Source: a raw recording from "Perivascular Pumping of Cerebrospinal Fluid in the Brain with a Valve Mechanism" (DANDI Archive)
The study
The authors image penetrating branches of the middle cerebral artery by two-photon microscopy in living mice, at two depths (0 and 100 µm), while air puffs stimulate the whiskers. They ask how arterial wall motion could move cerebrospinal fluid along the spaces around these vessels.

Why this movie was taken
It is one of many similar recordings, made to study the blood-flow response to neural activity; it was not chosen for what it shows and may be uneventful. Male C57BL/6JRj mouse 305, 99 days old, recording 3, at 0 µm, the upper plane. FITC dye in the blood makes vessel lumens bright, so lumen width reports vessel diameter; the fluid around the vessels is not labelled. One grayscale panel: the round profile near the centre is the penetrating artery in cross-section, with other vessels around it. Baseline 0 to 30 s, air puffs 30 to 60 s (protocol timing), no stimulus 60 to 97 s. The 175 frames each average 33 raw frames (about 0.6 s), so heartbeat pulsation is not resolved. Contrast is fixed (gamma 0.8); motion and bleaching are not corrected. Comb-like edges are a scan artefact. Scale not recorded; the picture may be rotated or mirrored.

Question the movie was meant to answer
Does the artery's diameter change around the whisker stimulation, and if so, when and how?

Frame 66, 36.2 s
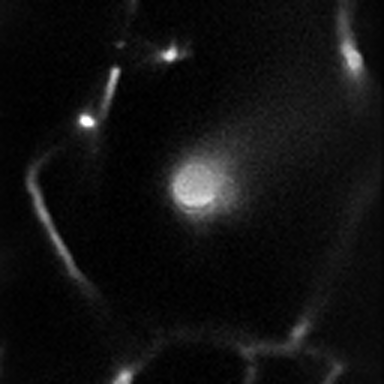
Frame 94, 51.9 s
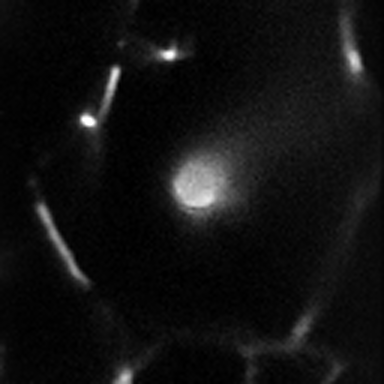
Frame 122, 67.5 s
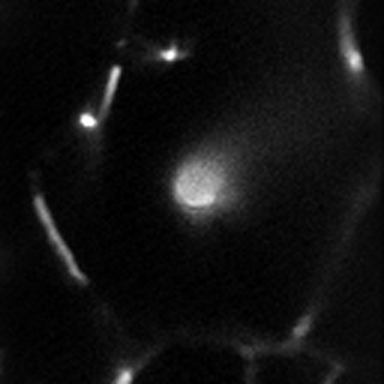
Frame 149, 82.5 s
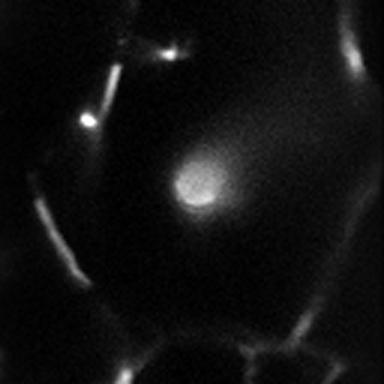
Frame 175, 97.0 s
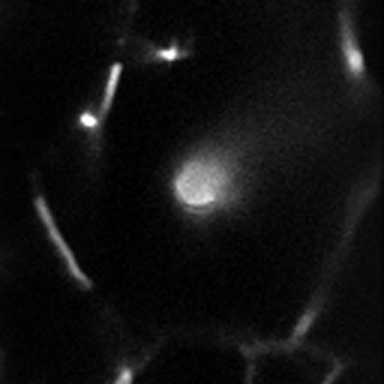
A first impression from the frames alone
The stalled blood slides as a unit, hovers for about six seconds, then returns to its starting place. Seen: in the kymograph the faint bands at the bend move away from their long-held positions near 74 s. They return near 80 to 81 s to nearly the same positions, and the near end of the plasma column moves with them. Neighbouring vessels shift far less. Inference: the plug is not fixed to the wall. A reversible pressure difference moved the whole column, and its return suggests an elastic or pressure-balanced resting place and not a one-way slip. A stalled capillary could thus act as a tiny pressure gauge for its network. The event falls about 14 s after the puffs end, so they have no obvious link to it.

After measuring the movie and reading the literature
Stalled capillary blood slides away, then returns
Once, in one mouse brain capillary where flow had stopped, the visible train of blood cells and plasma slid about two vessel-widths along the vessel for roughly six seconds, then went back to within about a pixel of where it had just been, although the vessel itself barely moved; the cause is unknown.

In one capillary of one mouse, a column of stalled blood slid out and came back. This is 1 of 8 stall episodes I could follow and 1 of 3 movies of that mouse; segments in the three other-mouse movies had no clear stall to test. The tests that would establish the cause could not be run: no pressure, breathing or movement record, no visible plug, no second excursion.

The capillary stops at about 53 s and stays stopped. About 20 s later the near and far ends of the bright plasma column shift by about 15 and 17 px on average (3 px is one raw pixel), and the faint plasma bands at the bend by about 10 px. From 80.3 to 80.8 s most of this is undone, and all return within about 1 px of their positions just before. Noise is about 1 px.

This is movement inside the vessel. The kink stays in place while the column crosses it, the lumen's centre line moves by only about 1 px, and outside frames with equal field shift leave the column near baseline. Averaging 33 raw frames cannot produce a slide along a fixed wall, but it can hide faster motion, and the three surges about 2.2 s apart may be aliased breathing. A single plane also hides both ends of the capillary, where an obstruction might sit.

Several measurements count against a simple elastic plug. The resting position had already crept by about 5 px (near end) and 12 px (far end; partly perhaps fading) earlier in the stall. A small sustained tissue shift, larger than in any other window of that length, accompanied the event, so a body movement may have caused both. In recording 1 of the same mouse a column drifted without returning, and in recording 4 a long-stalled column never moved by more than about 1.5 px. Ends and bands moved unequally. Arterial diameter showed no matching change.

Slow cell stripes in this capillary travel one way at 2-5 s and the opposite way at 28-30, 46-48 and 50-53 s, slowing into the final stall. The slide goes in the early direction. I infer, without test, a segment with little net pressure difference whose obstructed column was briefly displaced and restored. Slip with chance return remains possible, and 'pressure gauge' is not supported.

The nearest paper opened describes capillaries that stall repeatedly (PMC10495839). What is left as new is the single out-and-back movement. The source paper and two likely precedents could not be opened, so absence from print is weakly supported.

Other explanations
1. Focus or lateral shift imitating the slide (about 3%): rejected as main cause. Wall shift about 1 px against 15-17 px; kink fixed; seven outside frames with an equal or larger field shift (100, 101, 130, 148, 149, 170, 175) leave the near end at 95.8-102.2 px.
2. Body or brain movement driving both tissue and blood (about 40% as the trigger; compatible with the best reading). For: mean sideways tissue shift 0.85 px over the 11 event frames against at most 0.40 px in any such window elsewhere; diving vessel and rod brighten by 20-27%. Against: single-frame shifts of that size leave the column in place; within-event correlation is weak (0.36 for spot dx). Untested.
3. Slip and chance return, without elastic restoring (about 25%): not excluded by one event. The earlier creep and the non-returning drift in rec_16006559 favour it; return of both ends and the bands to about 1 px goes against it.
4. Arterial diameter as trigger (about 7%): equivalent diameter 51.6 px at 60-73 s, 51.1 in the event, 51.3 after; no matching pulse.
5. Whisker stimulation (about 3%): onset about 14 s after protocol end, one event.
6. Breathing aliased by 0.56 s averaging as the source of the three sub-peaks (unknown): three cycles only.

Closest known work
Nearest opened: PMC10495839 (passages read), Bessel-beam two-photon imaging of stalls in mouse cortex. Same: spontaneous stalls recurring in a subset of capillaries, recognised by the same cells staying between frames; it notes that even small shifts of cell position would mean flow of µm/s. Different: the passages found report no reversible excursion or reversal. Left as new: one stalled column moving out and back, in a capillary that also reversed its slow flow.
PMC12340613 (passages read): oxygen drop in spontaneous stalls; no column movement found with my terms.
PMC11537984 (passages read): leukocytes stalling near pericyte bodies in Alzheimer-model mice; a possible source of obstruction, no return slide found.
PMC8754422 (passages read): review of stalls; no slide found.
PMC6750893 (searched by word): no match for reversal or flow direction.
PMC8962364 (abstract only): pericyte loss and stalls.
Not open: PMC28114, recalled and untested, as reporting stalls and reversals of flow in single rat cortical capillaries; Tang et al. 2025 on frequently stalling capillaries. Either may hold a closer precedent.

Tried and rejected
Phase correlation with normalization=None failed on this library version. The first whole-pixel cross-correlation had a 1 px offset from the window centre and was replaced by a gradient-based fit. Drift, focus change and lateral motion as the whole explanation were tested and rejected. Arterial diameter as trigger: no matching pulse. The within-event correlation with brightness of the bottom vessel (r=-0.83, n=13) was one of 21 comparisons and absent outside the event (-0.02), so it was not used, though a real link is not excluded. The edge-sharpness test (20-80% width 6.6 px in the event, 8.0±2.8 before, 7.0 after) shows no blur but is weak, given that spread. Lengthening of the column from 53 to 72 s may be real creep or fading of the far end with depth; not resolved. Searches ran out.

